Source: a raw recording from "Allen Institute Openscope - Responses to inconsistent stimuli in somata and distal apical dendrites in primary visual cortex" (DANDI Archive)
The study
Head-fixed mice on a running disc were habituated to consistent visual sequences, then shown occasional inconsistent events over several sessions during two-photon imaging of pyramidal neurons in primary visual cortex. Each mouse was imaged in one plane: cell bodies or distal apical dendrites of layer 2/3 or layer 5. The authors ask how these compartments respond to pattern violations, and whether this changes with experience.

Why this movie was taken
It is one of 50 sessions in 13 mice, not chosen for what it shows. Awake female 433414 (Cux2-CreERT2;Camk2a-tTA;Ai93, 107 days); layer 2/3 distal apical dendrites, 60 µm deep; a few cell bodies may also lie in the plane. GCaMP6f brightens as calcium rises with activity. Left: fluorescence, fixed contrast. Right: dF/F against each pixel's median in this clip, 0% black to +48% white, dim pixels damped. Squares flow rightward (nasal to temporal) at 50 degrees/s; 25% reverse direction from 14.4 to 18.5 s. Recorded running speed is 0 throughout; pupil about 0.42-0.50 mm. 160 frames, 0-47.58 s, about 0.3 s apart, each averaging 9 raw frames, so fast events are blurred; motion-corrected by the authors, smoothed, 1.04 µm per pixel; may be rotated or mirrored.

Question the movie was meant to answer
Does dendritic calcium activity change, if at all, around the inconsistent flow, and where in the field?

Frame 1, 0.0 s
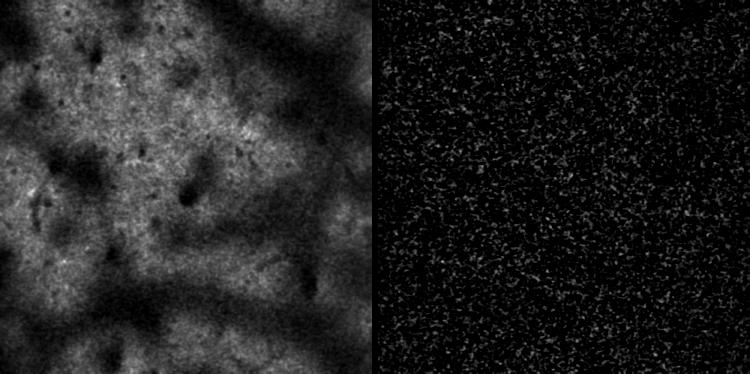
This plane lies in the superficial cortex, where the apical tufts of layer 2/3 pyramidal neurons branch just beneath the pia. GCaMP6f fills the finely granular felt of thin dendrites and spines, with a few brighter points that are probably branches or spines in cross-section. The broad dark bands are probably surface vessels and their shadows, since blood carries no indicator and absorbs light; the small dark holes are probably capillaries or unlabelled cells.

Tufts are known from other work to receive long-range input, including feedback from higher visual areas, while the basal and proximal dendrites receive more of the feedforward drive. Calcium enters through NMDA receptors and voltage-gated channels, during local dendritic spikes or when somatic spikes back-propagate. If feedback carries predictions, squares that reverse against the learned flow might alter tuft calcium, and the reversal at 14.4 s tests this.

For now the flow is consistent and the mouse is still. The tufts look quiet: dF/F shows only scattered, pixel-scale flecks spread across tissue and vessel shadow alike, as expected from photon noise, and the close-up shows no convincing branch-shaped rise. Calcium sits near each pixel's median, although weak or brief inputs could be hidden by noise and averaging.

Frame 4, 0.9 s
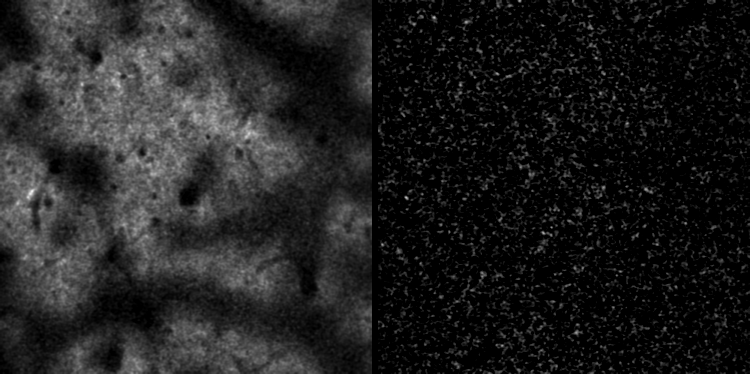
Two small dendritic elements probably had a brief calcium transient together, against an otherwise quiet tuft field. Both lie in the neuropil patch beside the thin, probably capillary-like gap, tens of micrometres apart. Their GCaMP6f signal rose above the noise by 0.3 s, stayed high at 0.6 s and had almost gone by 0.9 s, leaving a faint remnant near the upper one. That rise and sub-second decay fit a short burst of calcium entry read out by GCaMP6f.

Their shared timing suggests two branches of one neuron, perhaps invaded by back-propagating spikes, but separate neurons driven together would look the same, and no connecting branch is visible. A slight tissue shift is less likely, because neighbouring vessel edges did not brighten with them.

Elsewhere dF/F stays at noise level. The flow is still consistent, so this activity cannot be a response to the reversal; it shows that sparse, local tuft events belong to the baseline.

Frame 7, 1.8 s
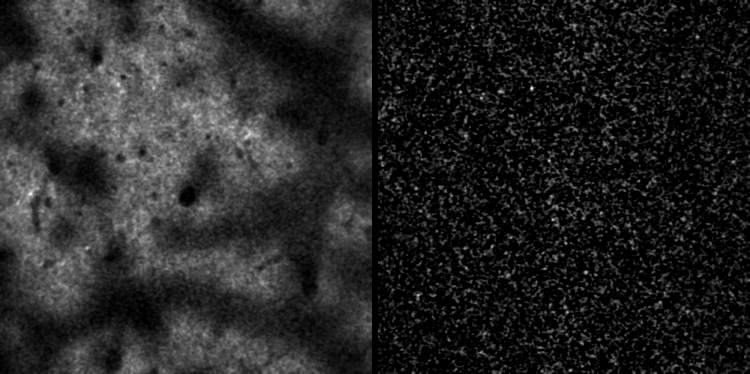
The tufts stay mostly quiet, with a few compact calcium signals that probably mark short dendritic segments or single spines. At 1.2 s GCaMP6f brightened at separate points, one in the bright, streaky neuropil near the broad vessel shadow and others toward a far edge of the field. All had faded by 1.5 s. Isolated points then appeared elsewhere at 1.5 and 1.8 s, none clearly lasting beyond one frame or outlining a branch.

Local synaptic calcium entry could look like this, as could a dendrite cut in cross-section by the plane. Such single-frame points are weaker evidence than the earlier paired transient, and photon noise or slight tissue movement could produce some of them.

The dF/F flecks become denser across the field by 1.8 s, but also over vessel shadow, so this is not good evidence of a neuropil-wide calcium rise. With the flow still consistent, this period samples ongoing baseline activity.

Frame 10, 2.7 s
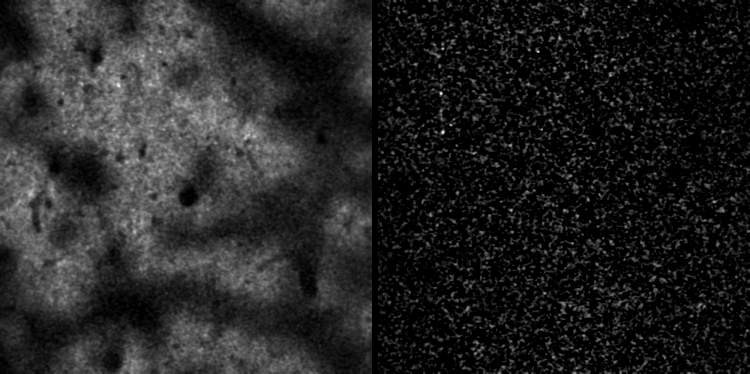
Small dendritic elements probably had another brief calcium transient, this time in the neuropil between the broad dark shadow and the round dark vessel profile. GCaMP6f brightened at one point at 2.1 s, together with a few scattered points in the neuropil above it. By 2.4 s that same point was larger, with a second spot about 14 µm away, and both were gone at 2.7 s. Returning to one site in two successive frames makes noise less likely than for the earlier single-frame points. The second spot lies too far away to be a spine of the first, so it is probably the next stretch of the same branch or a separate dendrite.

At 2.7 s several points light up in a row across the upper neuropil, with faint signal between some of them. They may trace one thin branch dipping in and out of the plane, but a single frame cannot establish this.

The denser flecks of 1.8 s have thinned, so no field-wide rise developed. Different small elements are active in turn under unchanged, consistent flow.

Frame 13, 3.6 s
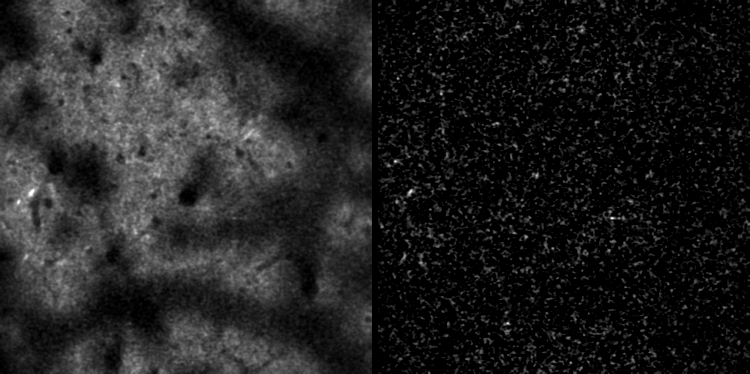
Short dendritic segments probably became active near the thin, capillary-like gap, where the earlier paired transient occurred. By 3.6 s an elongated GCaMP6f signal stands beside that gap at the site of the earlier upper element, about 20% above its baseline. Fainter curved signals lie farther along the same neuropil patch, and the earlier lower element there is also slightly raised. A return of both sites within about three seconds suggests that they belong to one neuron or share a drive, but this rise is weaker than the first and too new for its duration to be judged.

A depth or sideways shift is an unlikely cause, because the tissue stays in register and the neighbouring neuropil does not sharpen as these spots brighten.

One point in the upper row remains weakly visible at 3.0 s, but the row does not fill in, so a single active branch remains unproven. No field-wide activation develops under consistent flow.

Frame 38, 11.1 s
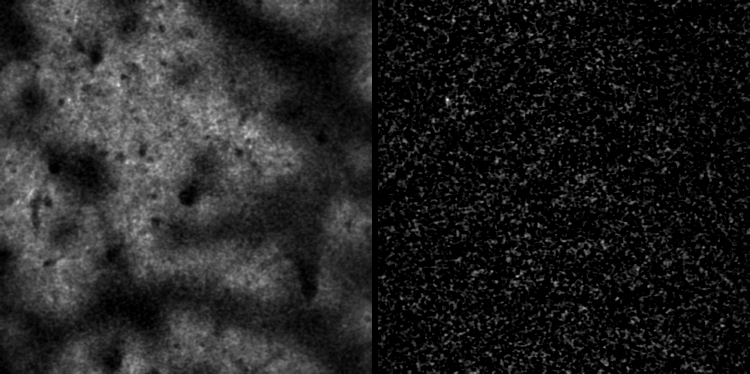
Tuft branches have a strong, scattered calcium burst at 8.1-8.7 s, the largest so far. Short segments in the middle neuropil lead at 8.1 s. At 8.4 s the spots beside the capillary-like gap peak, now a trio: the two that fired at 0.3 s plus one about 17 µm from the upper spot. A continuous dendrite just above the round vessel profile and a curved stretch in the upper neuropil are strongest at 8.4-8.7 s, when the gap spots have mostly dimmed, and both fade at 9.0 s. These lit stretches fit spike bursts or dendritic spikes better than single synaptic inputs. The staggered timing over nearly 200 µm suggests several neurons recruited within half a second, rather than one tuft invaded at once.

Smaller events surround it: a segment in the streaky neuropil at 3.9 s, the gap spots at 5.4-5.7 s, and a thin branch roughly 50 µm long between the lower vessel shadows, lit partly at 5.7 s and fully at 9.9 s.

GCaMP6f rises about 6% across the field around 8.7 s, but vessel shadows brighten too, so a neuropil-wide calcium rise remains unproven. Only one isolated point stands out at 11.1 s. The flow is still consistent, so even this burst belongs to the baseline.

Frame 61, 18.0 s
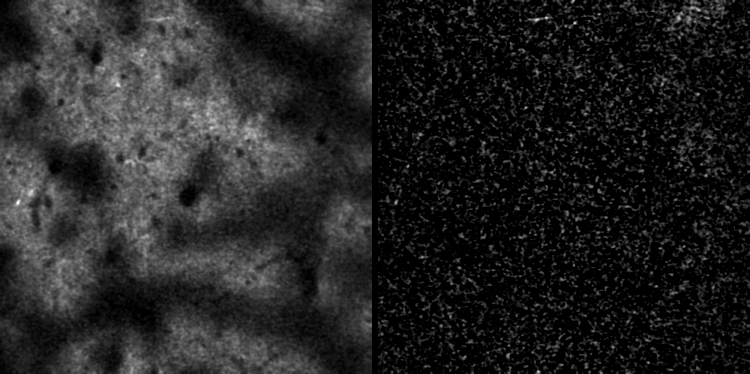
Tuft branches become active in turn after a quarter of the squares reverse at 14.4 s, but a denser burst came before. At 11.4 s many separate segments lit across the upper and streaky neuropil, with a short process beside the dark vessel profile in the lower neuropil, and most faded by 12.0 s. The tufts then stayed quiet from 13.5 to 14.7 s.

At 15.0 s GCaMP6f brightens in short, angled segments in the streaky neuropil, one of them already active at 3.9 s, with fainter segments strung toward a far edge. An upper branch, a spot and a short process beside the round vessel profile light together at 15.6 s. The gap trio follows at 16.2-16.8 s, then a cluster above the broad dark profile at 17.4 s and an arc of upper segments at 17.7 s.

Their scattered places and times suggest separate neurons or branches. Reversal-driven feedback could recruit them, but the gap trio and streaky segment were also active under consistent flow, and no frame after the reversal so far matches 11.4 s.

A corner patch of neuropil brightens diffusely by about 15% at 17.7-18.0 s. The tissue stays in register, so a calcium rise in blurred processes or a cell body just out of focus is a better guess than movement.

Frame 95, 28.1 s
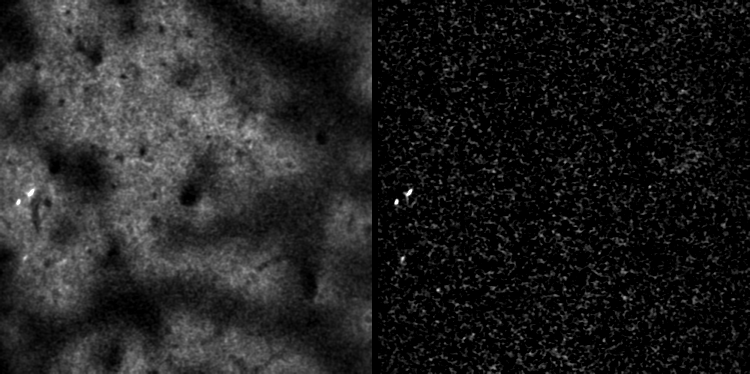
The gap trio has its strongest transient so far just as consistent flow returns. All three spots jump at 18.6 s, by roughly 40-60%, within one frame of the change at 18.5 s. The close pair stays active until 20.3 s, while the third spot, some 60-70 µm away, has largely faded by 19.5 s. A long spike burst in one tuft could do this, with calcium clearing or spikes failing differently by branch; in layer 2/3 cells, back-propagating spikes raise calcium in some branches but not their sisters (PMC8979587). The restored flow may have triggered it, but this trio also fires unprompted, so one coincidence proves little.

The trio fires weakly at 26.0 s and is sustained again at 27.2-28.1 s, nearly nine seconds after flow resumed.

Other dendrites take turns. A fan of fine upper branches lights at 18.9 s and segments around the lower vessel shadow at 21.5 s. The cluster above the broad dark profile, active at 17.4 s, repeats at 27.2 s. A thick process beside the lower dark vessel profile fires at 27.5-27.8 s.

At 25.7 s short segments flash around the gap. The gap itself stays dark and the tissue in register, so brief dendritic calcium is likelier than a shift.

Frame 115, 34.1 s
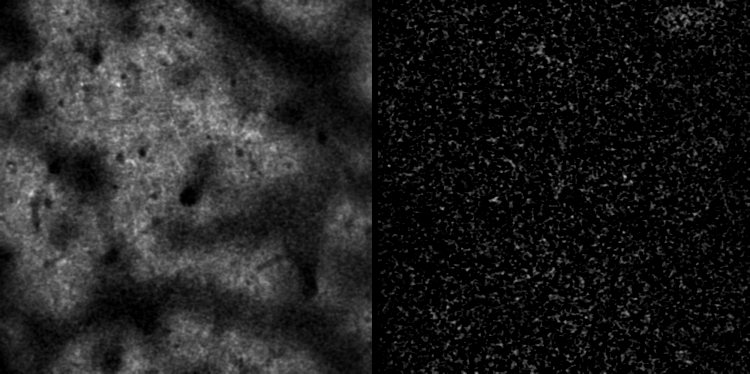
An upper branch and a short process beside the round vessel profile fire together at 30.8 s, the strongest event of this interval. GCaMP6f rises about 80% in the upper branch and nearly 60% in the process roughly 150 µm below it, with a spot between them. The same three places lit together at 15.6 s during the reversal, so they probably belong to one tuft or to neurons with a shared drive that is also available under consistent flow.

The gap trio stays active, peaks again at 29.0 s and has ended by 29.6 s. The close pair fires once more at 32.3 s, with faint signal joining its two elements, which strengthens the case for one dendrite. Its activity before, during and after reversal fits a repeatedly active neuron better than a violation-specific response.

At 30.5 s an angled stretch lights in the neuropil tongue between two vessel shadows, with compact segments roughly 80 µm away across the shadow. This repeats the 21.5 s pattern, another sign of a recurring unit.

Isolated upper points follow at 32.9-33.5 s, and the tufts are nearly quiet at 34.1 s. The diffuse corner signal returns without measurable tissue movement, so local calcium in blurred neuropil or an out-of-focus cell body remains the better guess.

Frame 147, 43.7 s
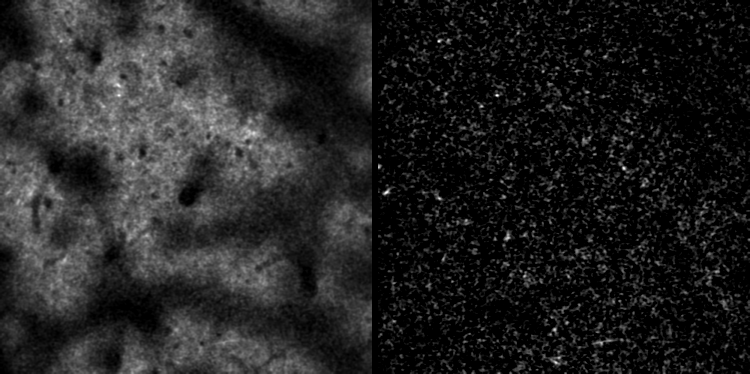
Tuft branches keep firing in clusters under consistent flow, well after the reversal ended. The densest comes at 38.0-38.6 s. A segment in the streaky neuropil lights first, having also fired at 3.9, 15.0 and 36.8 s, together with one end of the thick process beside the lower vessel profile. A thin vertical branch in the lower neuropil follows, then several upper segments. Before this, a curved process hugging the round vessel profile lights alone at 35.6 s, and the gap trio fires at 36.2 s.

A longer run in the upper neuropil follows. Segments light at 39.5-40.1 s, and the upper branch with the spot and process near the round vessel, seen together at 30.8 s, returns weakly at 41.0 s. A tight group of points lights at 41.9 s, and part of the branch above that vessel, strongest at 8.7 s, at 42.2 s. Some branches therefore return while others take their turn, as expected from a limited set of repeatedly active neurons.

Flecks are denser around 38.3, 41.3 and 41.9 s but extend into vessel shadow, so a neuropil-wide calcium rise remains unproven.

At 43.7 s a short segment, roughly 30 µm long, is weakly active beyond the lower vessel shadow. Such dense baseline clusters make the sequence after the reversal look unexceptional.

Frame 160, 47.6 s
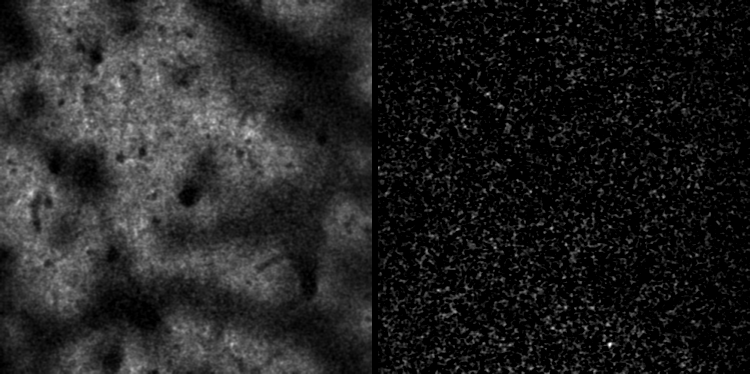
A thick process beside the dark vessel profile in the lower neuropil undergoes the strongest calcium transient of the clip. It starts at 45.2 s, brightest toward its broad lower end, and fills the upper end by 45.5 s. GCaMP6f rises about 150%. The lit stretch is roughly 25 µm long and 6-8 µm wide, against 4-5 µm for the thin branches, so an obliquely cut apical trunk is likelier than a tuft twig; a small cell body is possible. Thin segments up to about 150 µm away light at 45.5 s, which fits spikes invading one tuft, although separate neurons firing together are possible. The process has darkened by 46.1 s.

Other branches light before and after. A thin dendrite in the small neuropil island near the lower vessel profile fires at 44.0-44.3 s. At 46.1 s many fine branches light around and below the capillary-like gap. The gap trio fires at 44.9 s and again at 46.4 s, when the upper branch and the spot and process near the round vessel also return as a set, as at 15.6 and 30.8 s. The tufts then quieten apart from brief points.

The clip shows sparse, scattered activity before, during and after the reversal, with its strongest branch events under consistent flow. One trial reveals no clear violation response, but cannot exclude a small one.

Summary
Apical tufts of layer 2/3 pyramidal neurons receive long-range input just beneath the pia, and GCaMP6f reports calcium from local dendritic spikes or back-propagating somatic spikes. Here the tufts showed sparse events, mostly lasting one or two frames, in a limited set of branches that often returned. Two spots beside the capillary-like gap fired at 0.3-0.6 s; with a third spot close to the upper one they form a trio. Separated branches burst at 8.1-8.7 s and again at 11.4 s. After a quarter of the squares reversed at 14.4 s, scattered segments followed one another from 15.0 to 17.7 s, including the trio at 16.2-16.8 s. As consistent flow returned, the trio fired most strongly at 18.6 s, its close pair lasting to 20.3 s. It fired again at 27.2-29.3, 36.2, 44.9 and 46.1-46.4 s, and its close pair at 32.3 s. An upper branch and a process beside the round vessel lit together at 15.6, 30.8, 41.0 and 46.4 s. Upper branches clustered at 38.0-42.2 s. The thick process beside the lower vessel profile fired strongly at 27.5-27.8 and 45.2-45.5 s, and weakly at 11.4 and 38.0 s. By 47.6 s only isolated points remained. Field brightness wandered by about 6%, but vessel shadows followed it, so no field-wide calcium rise was established.

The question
This movie answers the question only partly. Dendritic calcium did change during the inconsistent flow: the field was quiet at 13.5-14.7 s, then segments lit in the streaky neuropil beside the broad vessel shadow (15.0 s), in the upper neuropil and near the round vessel profile (15.6 s), at the gap (16.2-16.8 s), above the broad dark profile (17.4 s) and in the upper neuropil (17.7 s). The amount was ordinary: about 3.5 active segments per frame against 3.0 outside the reversal, near the middle of all windows of that length. The bursts at 8.7, 11.4, 45.5 and 46.1 s were larger, and most sites active during the reversal also fired without it, so no clear reversal-specific response or location emerges. The trio's strongest event began within one frame of the return to consistent flow, but it fires about a dozen times in the clip, so chance could explain that. The thick process had no clear event during the reversal. With one reversal and frame averaging, a small or branch-specific effect cannot be excluded.

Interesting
1. The thick process may activate in parts. Its weaker events (11.4 and 38.0 s) occupy the upper end, the 27.5-27.8 s event the lower end, and the 45.2-45.5 s event begins strongest at the lower end and then fills both, about 25 µm. This could mean compartmentalised calcium, or two touching processes. Confidence is low, because only four events were seen; a sideways tissue shift is unlikely, as the field stays in register to within half a micrometre. Faster imaging with a depth stack and a calcium-independent structural label would test it.

2. The gap trio repeatedly fires together. The two close spots, 17 µm apart, follow each other almost exactly (correlation about 0.9), and the third, 58-69 µm away, correlates at 0.75-0.8, far above unrelated places in the field. One neuron is very likely for the pair and fairly likely for all three. Yet the third spot can fall silent while the pair stays active, as at 19.8-20.3 s. Branch-specific failure of spike-evoked calcium, known in layer 2/3 cells (PMC8979587), could explain that. Sparse labelling and tracing, or simultaneous soma imaging, would test this.

3. Some distant branches recur as fixed sets: the upper branch and the process beside the round vessel, about 150 µm apart, at 15.6, 30.8, 41.0 and 46.4 s, and segments around the lower vessel shadow at 21.5, 30.5 and 46.1 s. Each set could be one wide tuft, or neurons sharing an input (moderate confidence that the sets are real, low for which). A diffuse corner patch also brightens by about 15% near 18, 34 and 38 s without measurable tissue movement, perhaps a cell body just out of focus. A depth stack and many more trials would show what these units are and whether reversals recruit any of them.

